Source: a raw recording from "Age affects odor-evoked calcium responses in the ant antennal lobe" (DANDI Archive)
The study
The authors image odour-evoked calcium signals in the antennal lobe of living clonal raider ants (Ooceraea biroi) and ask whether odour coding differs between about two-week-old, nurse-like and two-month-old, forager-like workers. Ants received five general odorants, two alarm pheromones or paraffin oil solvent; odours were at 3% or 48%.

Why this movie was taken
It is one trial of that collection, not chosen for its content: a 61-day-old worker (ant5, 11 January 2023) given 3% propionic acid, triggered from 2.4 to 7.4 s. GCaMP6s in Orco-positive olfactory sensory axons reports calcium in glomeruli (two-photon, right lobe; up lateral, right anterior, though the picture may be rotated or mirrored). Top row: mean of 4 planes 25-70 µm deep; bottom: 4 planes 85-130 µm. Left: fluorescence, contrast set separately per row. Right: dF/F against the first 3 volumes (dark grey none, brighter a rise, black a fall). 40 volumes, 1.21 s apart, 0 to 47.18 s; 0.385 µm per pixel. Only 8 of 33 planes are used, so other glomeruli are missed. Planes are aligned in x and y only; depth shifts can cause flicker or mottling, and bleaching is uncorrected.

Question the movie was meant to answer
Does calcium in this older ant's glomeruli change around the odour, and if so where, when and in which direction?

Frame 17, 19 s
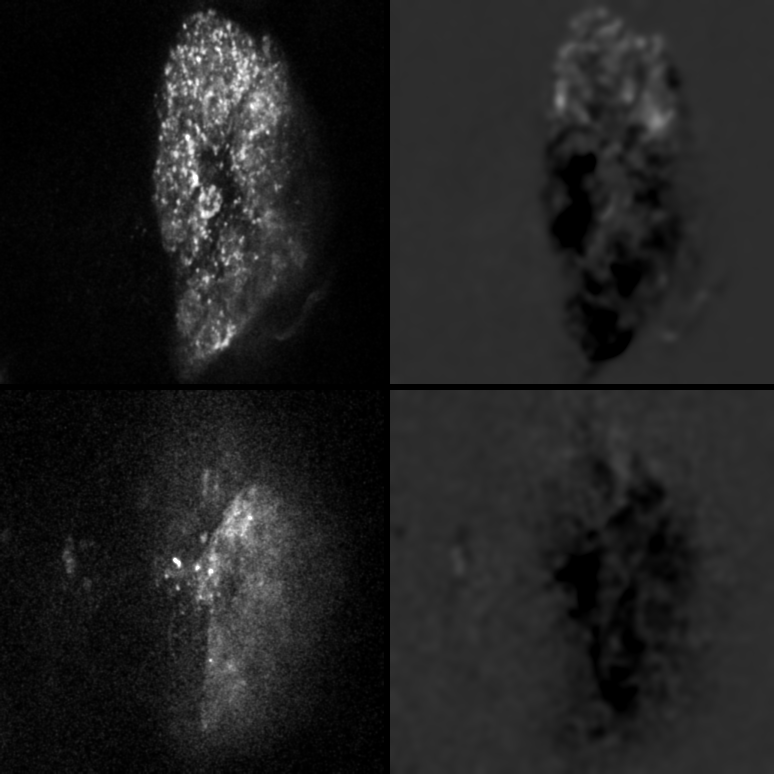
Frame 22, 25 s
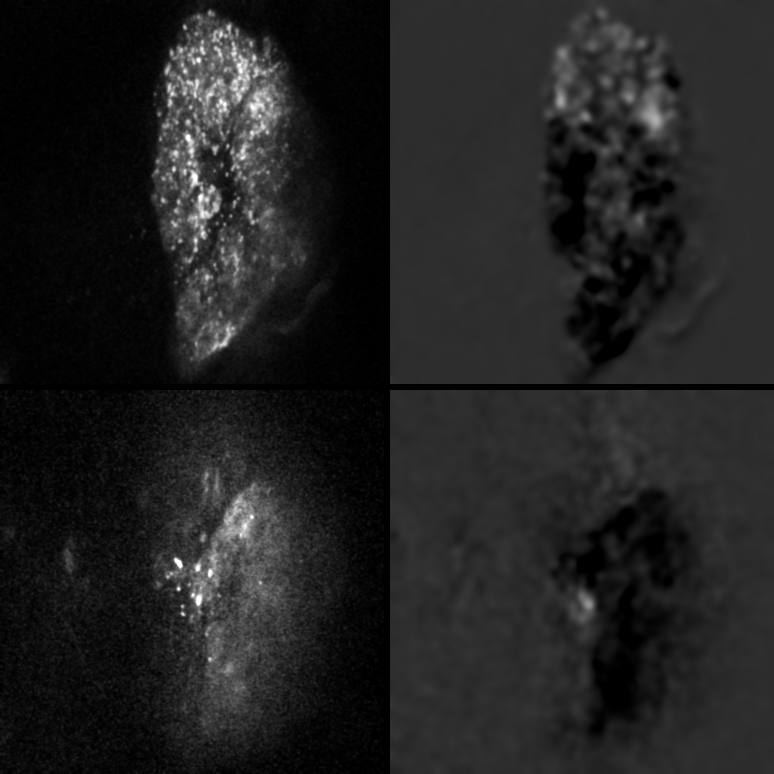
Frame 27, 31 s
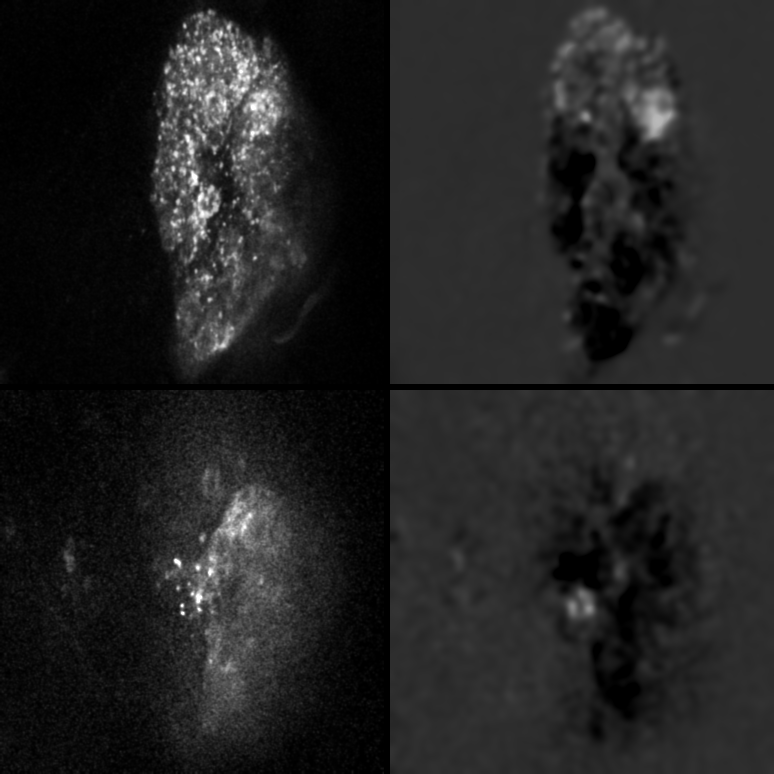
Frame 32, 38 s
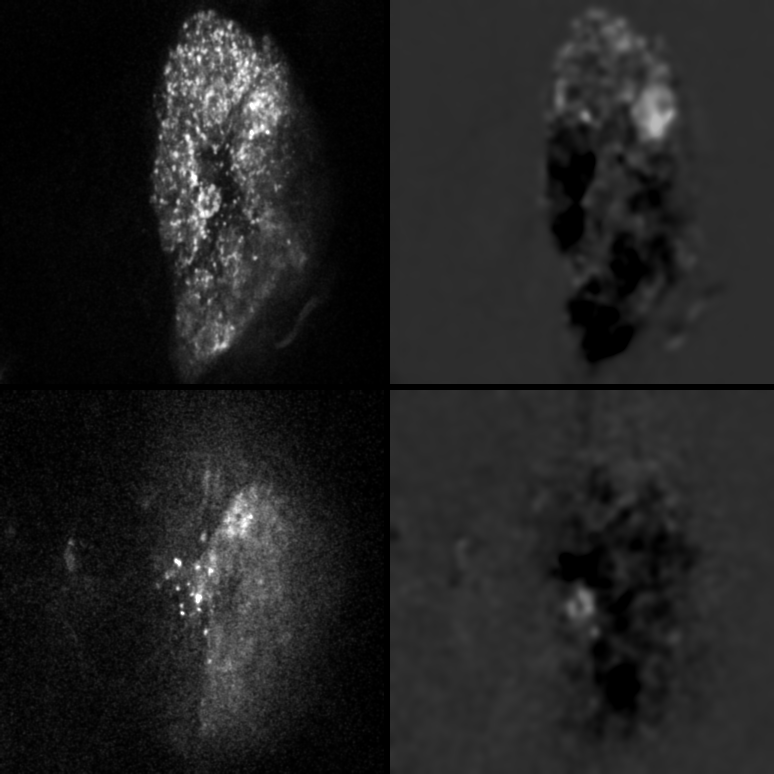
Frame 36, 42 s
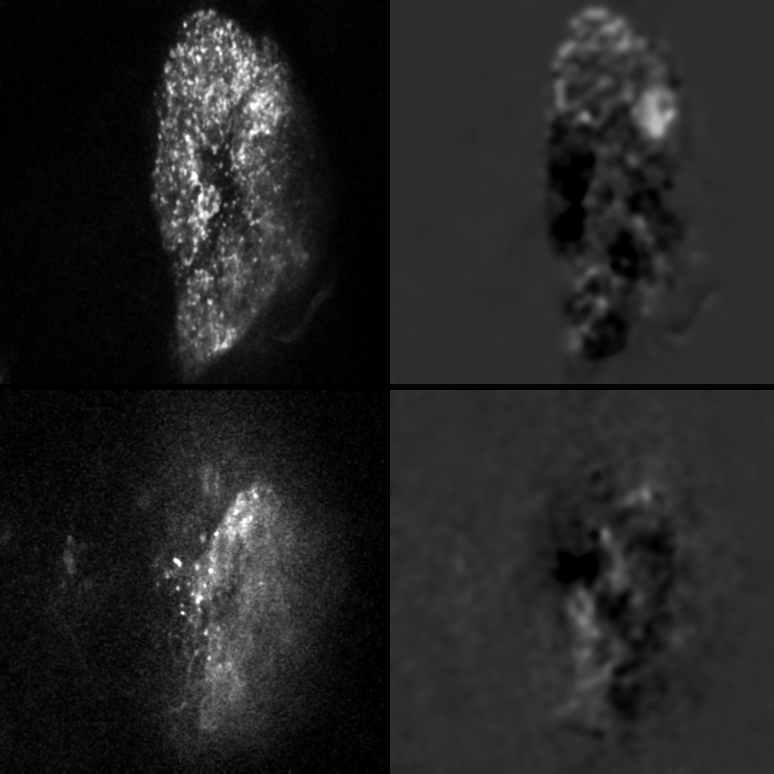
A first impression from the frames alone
One glomerulus starts gaining calcium signal well after the odour has ended, then holds a plateau. The frames show this glomerulus near baseline through the pulse and at 16 s, brightening from about 17 s, filling by about 28 s and still clearly bright at 47 s. My notes put its brightest part at about 70% above baseline on the plateau and 56% at the end. It does not step when the deep tissue jumps at 22 s and 40-42 s. The same onset was noted in a second 3% propionic acid trial of this ant, with a slight dimming in its ethylpyrazine trial. GCaMP6s kinetics are far too fast to explain a delay of about 14 s. Inference: slow delivery of a sticky acid, a true off or delayed response, or slow disinhibition of tonically active terminals.

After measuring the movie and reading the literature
One ant glomerulus brightens late after propionic acid
In one older ant, a single odour-processing unit began to brighten about seven seconds after a five-second puff of weak propionic acid should have ended and stayed bright to the end of the recording, in both of the acid trials available; whether the acid vapour arrived late or the nerve cells answered late could not be tested.

The tests that would settle the cause could not be run: no vapour trace, no solvent or 48% acid trial, and no z-tracked signal. What follows is an observation in one ant, with an inferred cause.

The observation holds. One glomerulus-sized patch on the lateral anterior side stays near baseline through the nominal pulse and until about 15 s, then brightens: +13% at 16.9 s, +71% at 34 s, about +50% at the end. Fitted raw onset is 14.75 s; neighbours gain 3% on average while the patch gains 61%. In the repeat trial the same place starts low again and rises from 15.0 s, making 2 of 2 acid trials. In 1 of 1 ethylpyrazine trial it only dims with its surroundings. It could not be matched securely in either of two other acid ants.

Could averaging four planes have made it? Partly, perhaps. The patch's texture match falls more than in most neighbours, and three tissue components fitted to all frames reproduce the trace closely. But components trained before the rise leave at least +54% unexplained, more than any distant disk, and none of 427 distant disks rises as much. The ethylpyrazine trial has the same medial darkening without the patch, and puncta keep their positions. It is not the only riser: a smaller posterolateral patch also brightens in both acid trials.

Why so late? In the same ant, ethylpyrazine raises a different, deep patch with fitted onsets of 7.5-10 s, and an alarm odour in another ant starts near 5.3 s; both outlast the pulse. Late onset and persistence are thus usual in this small sample, with acid latest. The olfactometer sends air through vials and a manifold after a 3 s delay, and I found no vapour measurement. Adsorption and release are known to make arrival odorant-specific. I favour late, lingering vapour, at about 55%. Against this, the two other acid ants show mixed onsets from 5.5 to 22 s, and a few disks in the main movie fit an early rise; motion may account for these, but a purely physical delay is not demonstrated.

The main biological rival is a true off response, known in fly receptor axons, including after propanoic acid (PMC5960692). Only the long lag, in an ant, would be new.

The source paper reports propionic acid activating G4, with traces captioned at 48%; no delay is mentioned in the passages read. Its peak window, frames 9-14, averages -4% and +1% for this patch in the two trials, so such a late responder could be missed by that measure.

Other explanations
1. True off or intrinsically delayed receptor response, about 20%. For: Drosophila receptor axons show off responses, some after negative responses to propanoic acid (PMC5960692); a few sites in the acid trials seem to rise earlier. Against: starts about 7 s after nominal end (7.4-8 s); the small dip near 7 s also occurs at this place with ethylpyrazine.

2. Depth motion, or a mix of motion and calcium, about 15%. The mean of 4 planes 15 um apart, aligned only in x and y, could create or enlarge such a rise. For: lateral tissue brightens 6-12% while medial tissue darkens about 20%; texture match falls more in the patch than in most neighbours; with three tissue components fitted to all frames, the rest of the lobe reproduces the trace with R2 0.95 and 0.89, though such components can absorb the glow of the patch and other responders. Against: trained only on the first 14 volumes, the same components leave +54 to +66% (main) and +58 to +75% (repeat), while null disks reach at most +35% and +46%; 0 of 427 distant disks match it; the ethylpyrazine trial has the medial darkening without the patch; puncta keep position. The deep row directly below falls (to -19% main, -10% repeat), close to its surroundings, and shows no compensating step.

3. Slow disinhibition of tonic terminals, about 5%: no acid-specific early suppression seen.

4. Solvent, air-flow, spontaneous or brain-state response, about 5%: same timing in 2 of 2 acid trials, absent in 1 of 1 ethylpyrazine; no solvent trial to exclude it. The paper says each ant first showed a constant baseline to paraffin oil.

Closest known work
Nearest opened: PMC5960692 (Drosophila calcium imaging, passages opened). Same: off and prolonged calcium responses in receptor axons, including negative-then-positive off responses to propanoic acid. Differs: 10 s near-rectangular pulses measured by photoionisation; most positive responses fall rapidly. Left as new: only an ant glomerulus with a roughly 7 s lag after nominal offset, in one ant, with the stimulus unmeasured.

PMC6890726 (odour stimulus review, passages opened): adsorption and transport give odorant-specific timing; no such long delay in the passages read.

PMC3499765 (Drosophila receptor neurons, passages opened): IR neurons respond steadily to long butyric acid pulses and to sub-second pulses; no late onset.

PMC2841603 (Camponotus fellah, passages opened): some projection neurons peak several hundred ms after offset or have a tonic tail; sub-second scale.

PMC11265976 (source, opened): same preparation, no such delay noted.

PMC13066794 (locust and mouse post-odour activity; not opened, search abstract only): persistent OFF ensembles downstream.

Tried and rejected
- Bleaching, saturation, repeated frames: cannot produce a local rise.
- Local or lobe-wide brightening: ring division keeps the rise; 0 of 427 distant disks match it.
- Acid-specific early inhibition: the dip near 7 s is shared with ethylpyrazine.
- First reader's slight dimming in ethylpyrazine as glomerulus-specific: disk -15%, ring -12%, so regional.
- The claim that late onset is common to all acid ants: narrowed, because the unselected grid gives mixed onsets in the two other ants; my 13.5-14.5 s examples in a check were picked after looking.
- Positive control: the same searches find the early ethylpyrazine patch (fits 7.5-10 s; half-rise 12.1 s) and alarm patch (half-rise 7.3 s).
- Not possible here: z-tracking, solvent, 48% acid, vapour. The earlier ant GCaMP paper was not found or not open.

